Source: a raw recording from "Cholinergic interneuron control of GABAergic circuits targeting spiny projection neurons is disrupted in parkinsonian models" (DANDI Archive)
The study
The authors compare striatal circuits in healthy mice and Parkinson's disease models, asking how cholinergic interneurons, which release acetylcholine, influence GABAergic interneurons that regulate spiny projection neurons.

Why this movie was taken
It is one of many repeated trials across fields, slices and mice, collected to compare electrically evoked acetylcholine release in control and Parkinson's-model mice. This is Parkinson's-model mouse 2, slice 1, field 2, trial 1 (male C57BL/6; keyword "dopamine depletion", method not given). A live 280 µm sagittal slice is imaged by two-photon at 920 nm. GRAB-ACh3.0, a membrane sensor, brightens when it binds extracellular acetylcholine. Left: fluorescence, fixed contrast. Right: dF/F against the 3 s before the pulse, black -20% to white +150%. The scanned disc is 50 µm across; corners and central dot are unscanned. There are 171 frames over 8.734 s, about 0.051 s apart. One electrical pulse is logged at 4.95 s (about frame 97), from a bipolar electrode outside the field. Smoothing over 3 frames and in space blurs exact onset and fine detail; flicker is photon noise. Motion and bleaching are uncorrected. No structure is labelled; the recording may be uneventful.

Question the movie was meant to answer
Does the acetylcholine sensor signal change around a single electrical pulse in this field, and if so when, where, how much and for how long?

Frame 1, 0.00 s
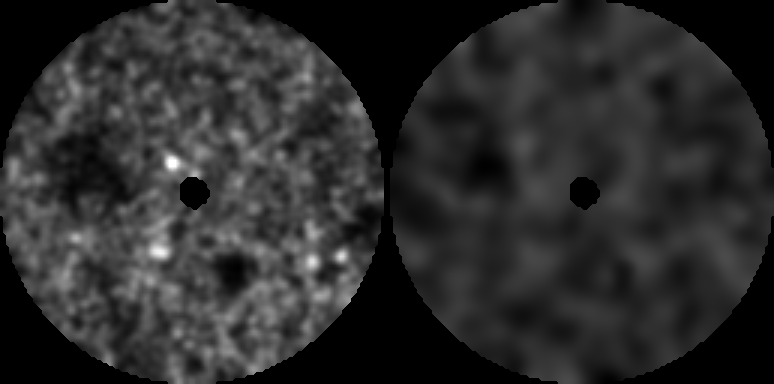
Striatal neuropil fills this field: a dense felt of spiny projection neuron dendrites, axons and glia, threaded in life by the axons of sparse cholinergic interneurons. These interneurons are known to fire on their own, even in slices, and their many varicosities release acetylcholine, which acetylcholinesterase breaks down quickly. The acetylcholine acts on muscarinic receptors and on nicotinic receptors, including those on GABAergic interneurons that restrain spiny projection neurons. Dopamine normally curbs cholinergic interneurons, partly through D2 receptors, so its loss may alter release. One electrical pulse will test how much acetylcholine the local axons can release in this Parkinson's-model tissue, and how long it lasts.

GRAB-ACh3.0 sits in membranes, so its fine, grainy fluorescence reports membrane-rich neuropil. The dark gap about 10 µm across is probably a cell body whose interior lacks sensor; the smaller one, about 5 µm, could be part of a soma, a process or a capillary. The few bright puncta could be sensor accumulations or autofluorescent lipofuscin rather than release sites.

The tissue is at rest, almost five seconds before the pulse. Sensor dF/F averages about 8% above the pre-pulse reference across the field, with noise-like mottling and no clear hotspot. So even and small an excess is probably sensor that has not yet faded under the laser, although slightly higher ambient acetylcholine would look the same.

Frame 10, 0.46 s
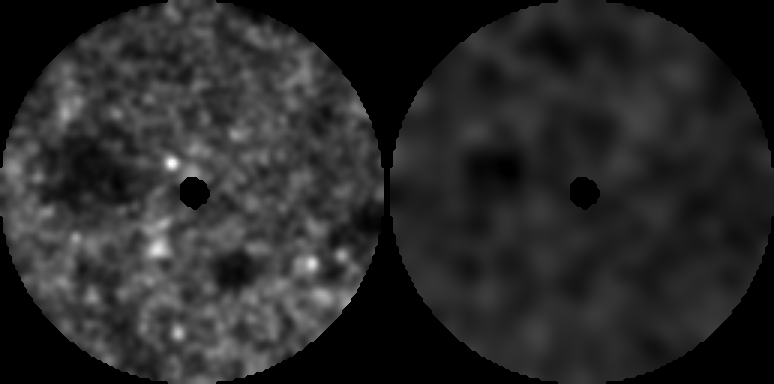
The cholinergic axons produce no detectable surge of acetylcholine over this half second, and the tissue stays at its resting state. Sensor dF/F slips evenly from about 8% to 5% above the pre-pulse reference, the opposite of release. Slow fading of the sensor under the laser probably explains it, though a gentle fall in ambient acetylcholine cannot be excluded. Faint light and dark patches move from place to place between samples, and none persists or spreads as released transmitter would.

The darkest patch now lies over the probable cell body. It also appeared there at the start but faded in between, so it is best read as photon noise where little sensor membrane gives a small baseline, not as a local fall in acetylcholine.

In other slice work, cholinergic interneurons fire spontaneously at a few spikes per second, so some release could be occurring here. If so, it is probably too small, too brief or too steady to stand out after smoothing. The soma-like gap and the brightest puncta hold their places, so the tissue is stable enough for comparison with the pulse.

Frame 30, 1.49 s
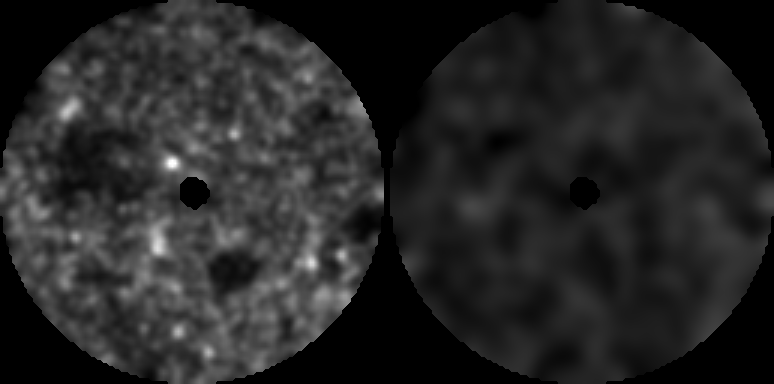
The striatal tissue stays at rest for another second, with no acetylcholine release that stands out from the noise. A small patch of neuropil near the centre brightens to about 25% at 0.82 s and is gone by 0.92 s. Flicker elsewhere in the field peaks as high, and smoothing shares light between neighbouring samples, so noise is the likelier source. Its brevity alone could not rule out a very small local release.

If the local cholinergic interneurons are firing, a second should include several spikes. Their asynchronous release, trimmed by acetylcholinesterase, probably adds up to a low, fairly even tone that dF/F cannot separate from baseline; silent or sparse cholinergic axons would look the same.

Sensor brightness keeps sliding evenly, from about 5% to 1-2% above the pre-pulse reference. The slide is slow and shared by the whole field, which fits bleaching better than a change in axon activity, and it could hide a slow change in ambient acetylcholine of similar size. The soma-like gaps stay in place.

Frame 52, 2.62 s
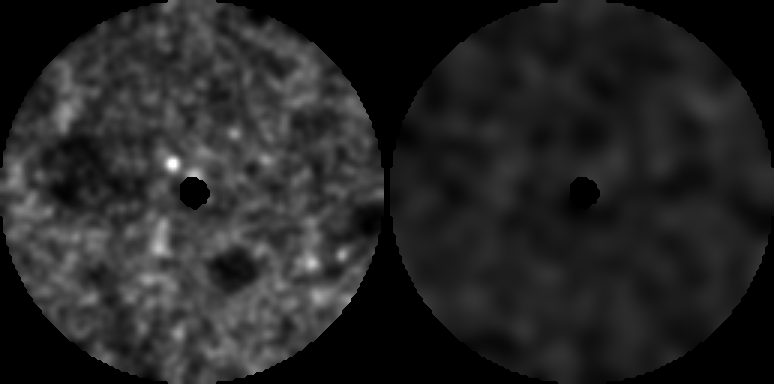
The striatal tissue stays at rest, and the cholinergic axons again produce no detectable acetylcholine transient. The weak sensor patches at 1.49 s, including one beside the probable cell body, do not persist, and those that follow keep changing place without spreading, as photon noise would.

From about 1.95 s the recording is inside the 3 s baseline window, so an average dF/F near zero is now partly built in. A brief, strong release would still stand out, and none does. Synchronized firing of many cholinergic interneurons would be expected to brighten the neuropil broadly. Its absence fits uncoordinated or sparse activity, probably helped by slicing, which cuts many of the cortical and thalamic inputs that can synchronize these cells in vivo. This quiet does not show whether dopamine depletion has changed tonic acetylcholine.

The soma-like gaps and brightest punctum hold their places, so the same tissue is being sampled.

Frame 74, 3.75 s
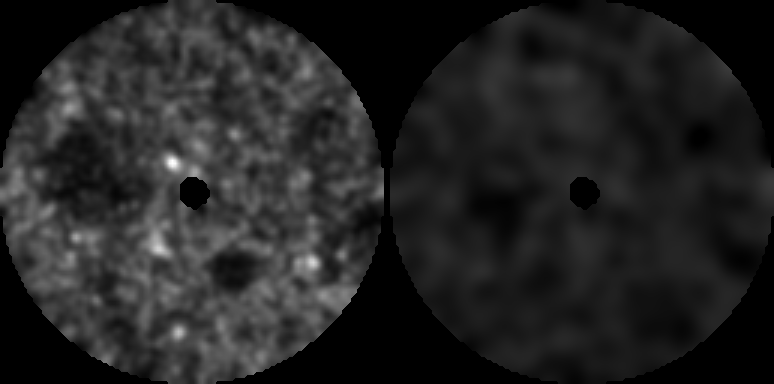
The striatal tissue remains at rest about 1.2 s before the pulse, and its cholinergic axons still produce no detectable acetylcholine transient. Sensor dF/F stays near zero, and its weak patches change place within a few tenths of a second. The darkest patch now borders the probable cell body, again where little sensor membrane makes photon noise look large, so it is weak evidence for a local fall in acetylcholine. A small punctum in the neuropil below the soma-like gaps looks brighter than at 2.62 s, but it flickers throughout the interval without a matching dF/F rise, so it is not a convincing release site.

This quiet matters for the test ahead. M4 muscarinic receptors act as autoreceptors on cholinergic interneurons and restrain their calcium channels and pacemaking (PMC11683150), so a recent strong release could weaken the next one. With no large release seen here, the terminals are probably not freshly depressed, although tonic autoreceptor inhibition would be invisible.

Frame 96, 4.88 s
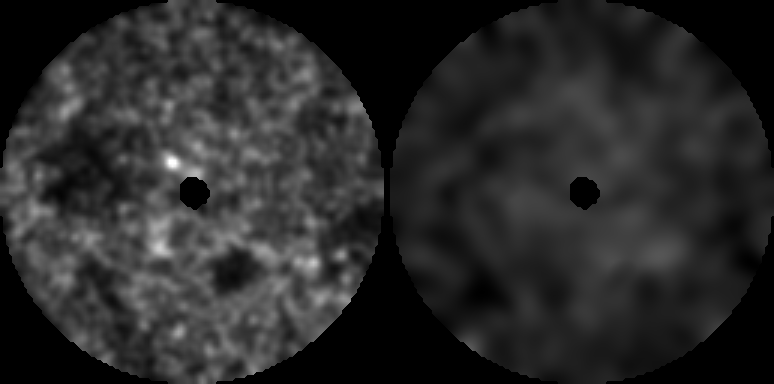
The striatal tissue stays at rest until at least 4.83 s, then the sensor brightens faintly but broadly at 4.88 s, the first trace of acetylcholine that is probably released in the next sample. Unlike the earlier shifting patches, this rise joins across the central neuropil at about 15% dF/F, strongest near the smaller soma-like gap, while the outer neuropil is still at zero.

The logged pulse is still about 0.07 s away, so axons cannot yet have responded to it. Each sample shares light with its neighbours through the 3-frame smoothing, and a true rise at 4.88 s would already have leaked into 4.83 s, which is flat. The rise is therefore best read as light borrowed from the following sample, not as release ahead of the pulse.

If it is evoked, its breadth fits many cholinergic varicosities releasing together, as expected when a pulse recruits their branching axons, rather than one active site. The soma-like gaps and brightest punctum hold their places, arguing against a gross tissue shift as the cause.

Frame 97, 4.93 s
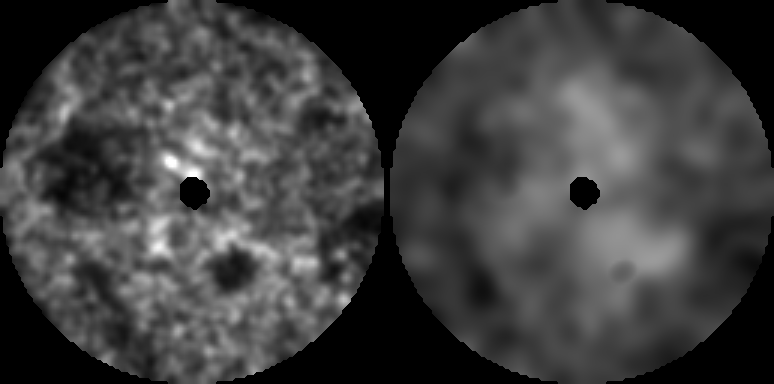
The cholinergic axons are now very probably releasing acetylcholine across the field: the faint sensor rise at 4.88 s has grown instead of fading. Within one sample, dF/F climbs to roughly 50% in the central neuropil and about 80% in its brightest patches, against about 18% near the rim, far above the earlier noise. The label still precedes the logged pulse by about 0.02 s, but this sample's scan may include the pulse and smoothing adds the next one, so release could be faster than this ramp suggests.

The neuropil brightens in several places together, strongest beside the smaller soma-like gap and in a band on the opposite side of the centre, with no travelling front. This fits many varicosities firing together, with uneven axon density or sensor expression probably shaping the patches. The large probable cell body rises about half as much as the neuropil around it, as expected where much of the light comes from outside responsive membrane. The smaller gap looks weak in the change map only because dim places are damped there. Its own fluorescence rises by at least as large a fraction as its surroundings, so acetylcholine reaches the sensor membrane around it too.

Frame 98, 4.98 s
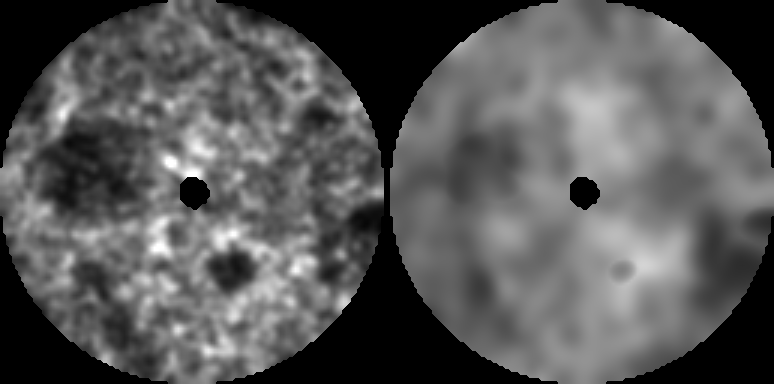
The cholinergic axons have now released acetylcholine across nearly the whole field, and the sensor is still filling. This first sample labelled after the pulse shows neuropil dF/F at roughly 50-70%, averaging about 60%, with about 110-120% beside the smaller soma-like gap. Growth over three samples, now past the pulse, makes evoked release by far the best explanation. Vesicles probably emptied within milliseconds, so much of this climb may be sensor binding and smoothing rather than continuing release.

The outer neuropil trails the centre by about one sample. Other fields recorded the same way, including one from a control mouse, show the same centre-first order, so it reflects when each part is scanned and not acetylcholine spreading outward.

The strongest patches keep their places, suggesting stable differences in release or sensor response. A zone about 10 by 7 µm between the smaller gap and the nearby rim reaches only about 10-15%. Its resting fluorescence is higher than average, so missing sensor cannot explain it. Fluorescence that does not respond, such as sensor inside a cell or lipofuscin, could dilute the signal there, or little acetylcholine may reach it. The large probable cell body also lags its surroundings.

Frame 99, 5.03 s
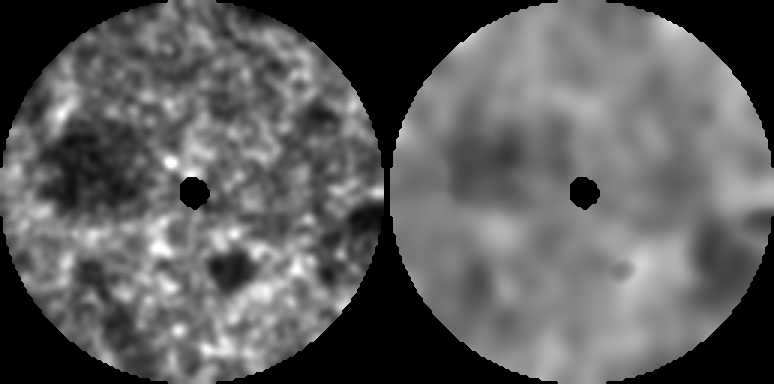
The acetylcholine response is at its peak. The rise across the field has slowed sharply, with most neuropil now at roughly 60-75% dF/F and a field average of about 67%. Release probably ended soon after the pulse, and sensor still binding acetylcholine may now be balanced by its loss to acetylcholinesterase and diffusion. The outer neuropil still gains while the centre slips from about 72% to 65%. This evening out is what the one-sample scan lag predicts, so it is no evidence that transmitter is diffusing toward the rim.

The band near the centre slips with its surroundings, from about 100% to 90%, but stays well above them. The patch beside the smaller soma-like gap also persists above 100%. Both fit denser release or better-responding sensor there.

The large probable cell body now stands out more clearly, at about 35-40% against 65% around it. Its interior probably contributes mostly unresponsive background, with some signal from membrane above and below, so it need not mean less acetylcholine around the cell.

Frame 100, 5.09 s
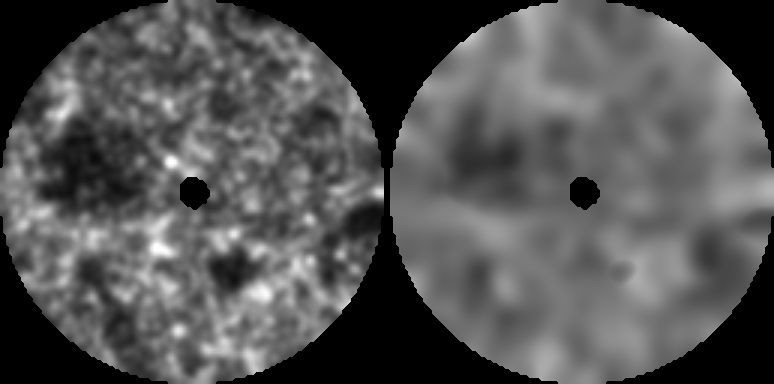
The acetylcholine response has passed its peak. The sensor has dimmed across most of the neuropil in one sample, from roughly 60-75% to 50-65% dF/F, and the patch beside the smaller soma-like gap has fallen from about 110% to 80%. The maximum at 5.03 s was therefore brief.

A broad fall with no new hotspot suggests that release from this pulse is over and acetylcholinesterase is clearing the transmitter, letting sensor molecules unbind. Free acetylcholine probably fell earlier and faster than this signal. The field average loses about a sixth in 50 ms, many times its noise, so the fall is real.

The centre dims further than the rim, as its one-sample lead in scanning would make it. A spot of rim neuropil beside the weakly responding zone stays near 80%, above the rest of the rim. This could reflect locally denser release or slower clearance. The soma-like gaps hold their places, arguing against a gross tissue shift.

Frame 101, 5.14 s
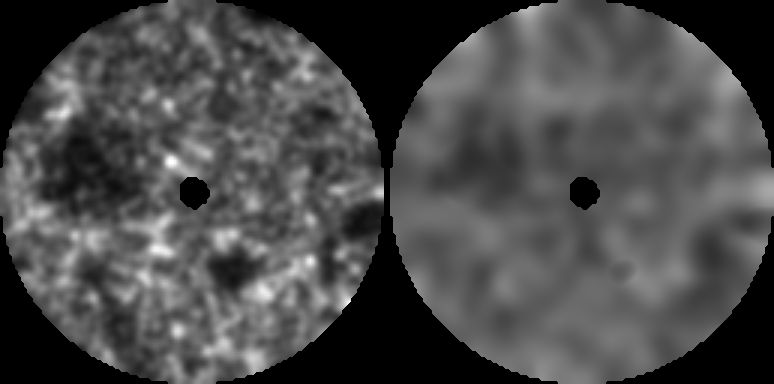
Acetylcholine is still being cleared from the neuropil, and nothing suggests further release. The sensor dims again, from roughly 50-65% to 35-50% dF/F across most of the tissue, and the patch beside the smaller soma-like gap falls to about 50-55%.

About 0.1 s after the peak, roughly a third of the signal is gone. In other striatal slices, a drug that inhibits acetylcholinesterase prolongs single-pulse GRAB-ACh3.0 signals without changing their peak (PMC13449880), so hydrolysis helps end such signals. Here acetylcholinesterase has probably already removed much of the free transmitter, and sensor unbinding may now help set the pace.

The rim neuropil averages somewhat brighter than the centre, about 47% against 39%, which its later place in the scan largely explains. The spot beside the weakly responding zone, still above 70%, exceeds that difference, perhaps because release was denser or clearance slower there. The large probable cell body remains less responsive than its surroundings, at about 20-25%.

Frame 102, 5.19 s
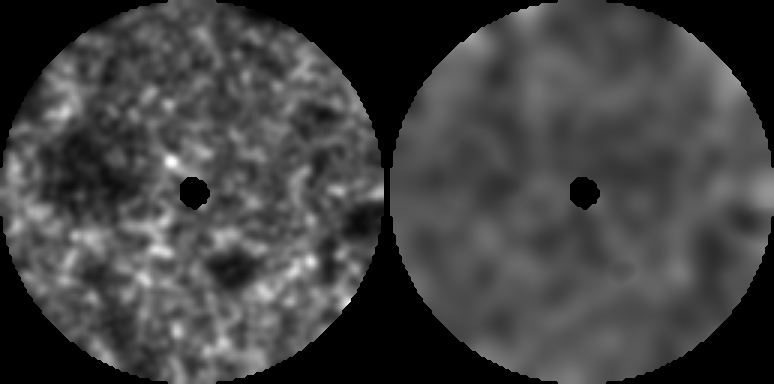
Acetylcholine clearance continues, and no new release interrupts it. The sensor dims from roughly 35-50% to 25-40% dF/F across most of the neuropil, including the band near the centre, and the patch beside the smaller soma-like gap falls to about 35-40%. About half the peak signal is gone some 0.16 s later. The absolute drops are shrinking while the fractional loss stays fairly similar, as expected if bound sensor is releasing acetylcholine into tissue where acetylcholinesterase has already removed most of it.

The large probable cell body no longer stands out. Its signal, about 25-35%, is now close to that of the surrounding neuropil, so its small internal changes are probably noise and its low response shows best near the peak.

The rim spot beside the weakly responding zone remains brightest, at about 60-65% against less than 40% for the rest of the rim. That gap is several times the spot's own noise before the pulse and has lasted several samples, which favours a real local difference in release, clearance or sensor response.

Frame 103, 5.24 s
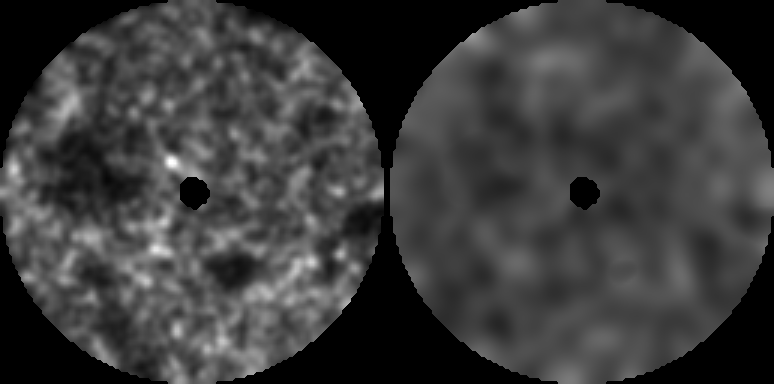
Acetylcholine clearance continues with no sign of renewed release. The sensor dims from roughly 25-40% to 20-35% dF/F across most of the neuropil, so about three-fifths of the peak signal is gone roughly 0.2 s later. The loss is again broad and smaller in absolute terms than the first drops, which fits bound sensor emptying into tissue where acetylcholinesterase has probably already removed most free transmitter. A residual signal therefore need not mean that receptors still see much acetylcholine.

As the mean falls, local differences become harder to trust. Small patches of neuropil hold near 40-50% while their surroundings dim, but this is within the flicker between samples and is not evidence of a new release site. Parts of the probable cell body fall well below the mean, no darker than several neuropil patches. The rim spot beside the weakly responding zone remains brightest but is now dimming too, to about 50%, so acetylcholine there is also being cleared.

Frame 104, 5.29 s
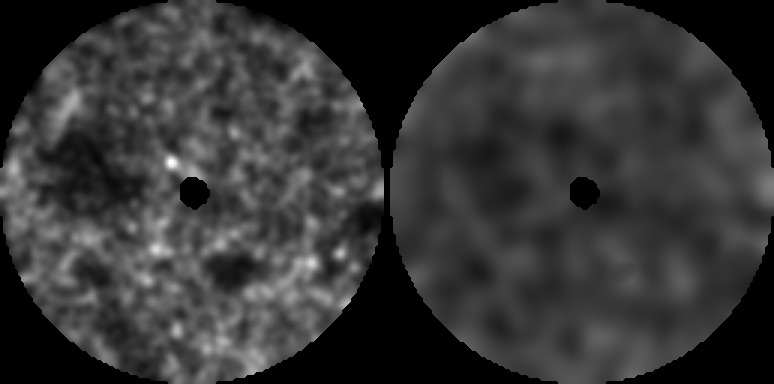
Bound sensor keeps emptying as the tissue returns toward rest, and the cholinergic axons show no second release. Sensor dF/F slips from roughly 20-35% to 15-25% across most of the neuropil, with a few patches near baseline, so about 70% of the peak signal is gone some 0.25 s later. The signal has lost roughly a fifth to a quarter of its remaining value per sample, halving in about 0.15 s. That near-constant fraction suggests one dominant limiting step, probably sensor unbinding after acetylcholinesterase has cut free transmitter. Nicotinic receptors on GABAergic interneurons would then have seen a briefer pulse than this trace.

Dips in the probable cell body and the neuropil near the centre are similar in depth, so neither marks a local acetylcholine deficit. The rim spot beside the weakly responding zone remains brightest, near 40-45%, but is still falling.

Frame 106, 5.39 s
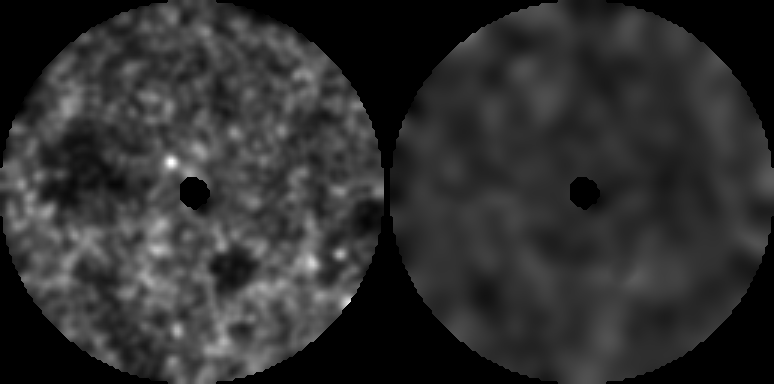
The acetylcholine response is nearing its end: bound sensor keeps emptying and no second release appears. Sensor dF/F falls from roughly 15-25% to 5-15% across most of the neuropil, so a little over 80% of the peak signal is gone some 0.35 s later. The mean has lost almost two-fifths in 0.1 s, matching the earlier rate and supporting one dominant decay step, with no slow tail yet. The rim spot beside the weakly responding zone falls to about 20-25%, and the probable cell body now blends with its surroundings. Patches near 25-30% in the neuropil above it resemble the flicker between samples.

What comes next could reveal tonic release. In other work, cholinergic interneurons can pause after a synchronized burst, and autoreceptors can curb their terminals. If the sensor had been detecting steady acetylcholine, a pause could take it below baseline. Here only scattered small patches dip to zero or slightly lower, within the noise, so no pause is shown.

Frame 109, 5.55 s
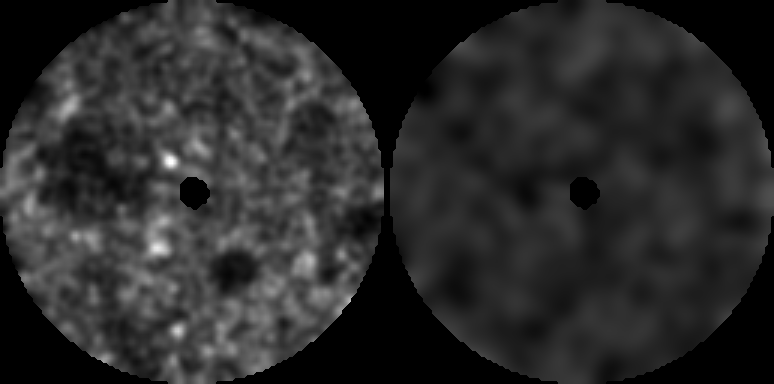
The evoked acetylcholine response has now almost ended, and the cholinergic axons show no second release. Sensor dF/F slips from roughly 5-15% to 0-10% across most of the neuropil, about 0.5 s after the peak. In any one patch the remaining signal is lost in flicker, but the field average of about 6% is well above its own noise, so roughly a tenth of the response remains. It lies close to the curve set by the earlier fall, so no separate slow tail is needed. The rim spot beside the weakly responding zone has fallen to about 20%, so its earlier advantage did not become a lasting acetylcholine pool.

A small neuropil patch near the centre dips to about -10% over the last two samples. It is isolated, and smoothing shares light between those samples, so noise is likelier than a local loss of tonic acetylcholine. A pause across many cholinergic interneurons should lower the sensor broadly if tonic transmitter were measurable, but most tissue is still at or slightly above baseline. A pause hidden beneath slowly emptying sensor remains possible.

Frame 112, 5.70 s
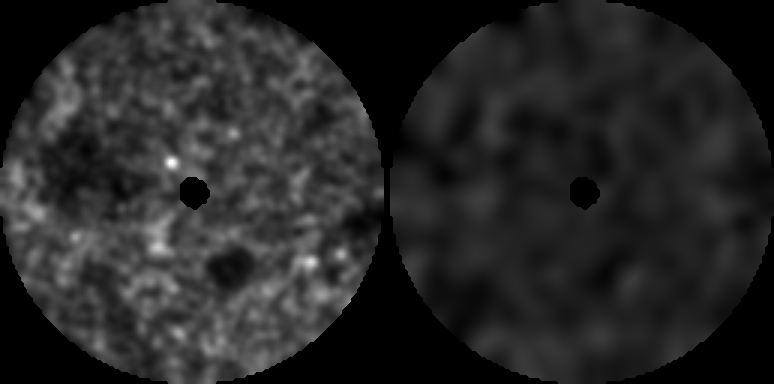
The striatal tissue is now almost back to rest about 0.75 s after the pulse, and the cholinergic axons show no second release. Sensor dF/F settles from roughly 0-10% to about -5 to +5% across most of the neuropil, with patches on either side similar to the flicker before the pulse. The field average, about 2%, is still a few percent above its level just before the pulse, as expected for the last of the bound sensor. The rim spot beside the weakly responding zone, the slowest to dim, has also merged with its surroundings. One pulse therefore produced a single acetylcholine transient, with no resolvable slow tail.

The dip near the centre at 5.55 s has filled in while other small dips appear elsewhere, supporting the noise reading. A patch near another part of the rim brightens to about 20% at 5.60 s, then shifts and fades, so it is not convincing release.

With bound sensor largely emptied, a strong, field-wide fall in tonic acetylcholine should be easier to see. None appears, but a pause would stay hidden if ambient acetylcholine was below the sensor's range.

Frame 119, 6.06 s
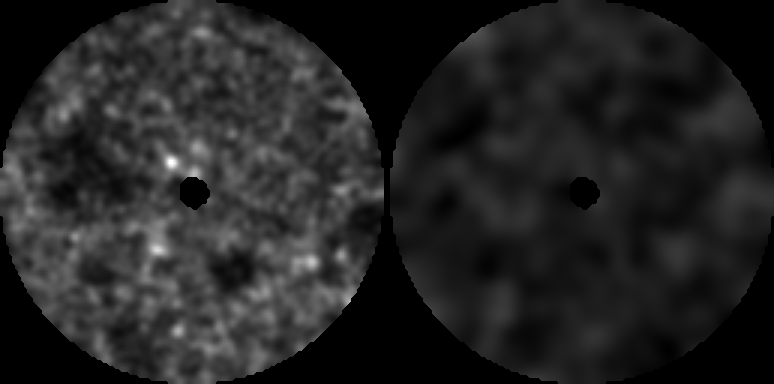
The striatal tissue stays at rest until about 1.1 s after the pulse, so its cholinergic axons show neither delayed release nor a synchronized rebound. Sensor dF/F remains around -5 to +5% across most of the neuropil. A spot at the rim near the large probable cell body reaches about 20% at 5.86 s but is gone by 5.96 s, and the dips around that cell body keep moving, as photon noise would where sensor is sparse.

In other work, cholinergic interneurons can pause for a few hundred milliseconds, partly through recurrent inhibition from GABAergic interneurons driven by nicotinic receptors, and then rebound. No field-wide dip or rise marks either phase here, so these axons probably returned to uncoordinated or sparse firing, though small changes in tonic acetylcholine would escape detection. Slower muscarinic signalling inside spiny projection neurons could outlast the transmitter, but this sensor cannot report it.

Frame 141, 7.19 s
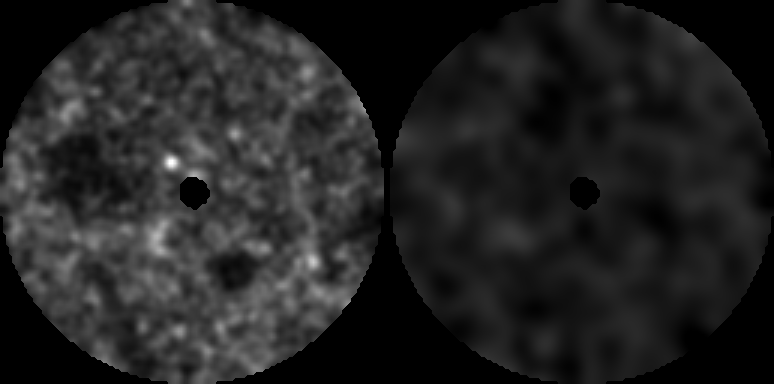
The striatal tissue stays at rest until about 2.2 s after the pulse, with no late acetylcholine release. Sensor dF/F averages about -1% at 6.06 s and between -2 and -3% by 7.19 s. This small, even decline follows the downward slope already present before the pulse, so bleaching explains it better than an undershoot in tonic acetylcholine. A dip beside the unscanned centre at 6.83 s is gone by 7.19 s, when another lies in the neuropil above it, so these resemble the flicker before the pulse.

The soma-like gaps and brightest punctum are still in place, so stimulation has not visibly shifted the tissue.

Quiet does not mean the cholinergic terminals have fully recovered. M4 autoreceptors on cholinergic interneurons (PMC11683150) or vesicle use could leave release weakened for some time, and only a second pulse could test that here. Whether dopamine depletion altered this response needs comparison with control mice.

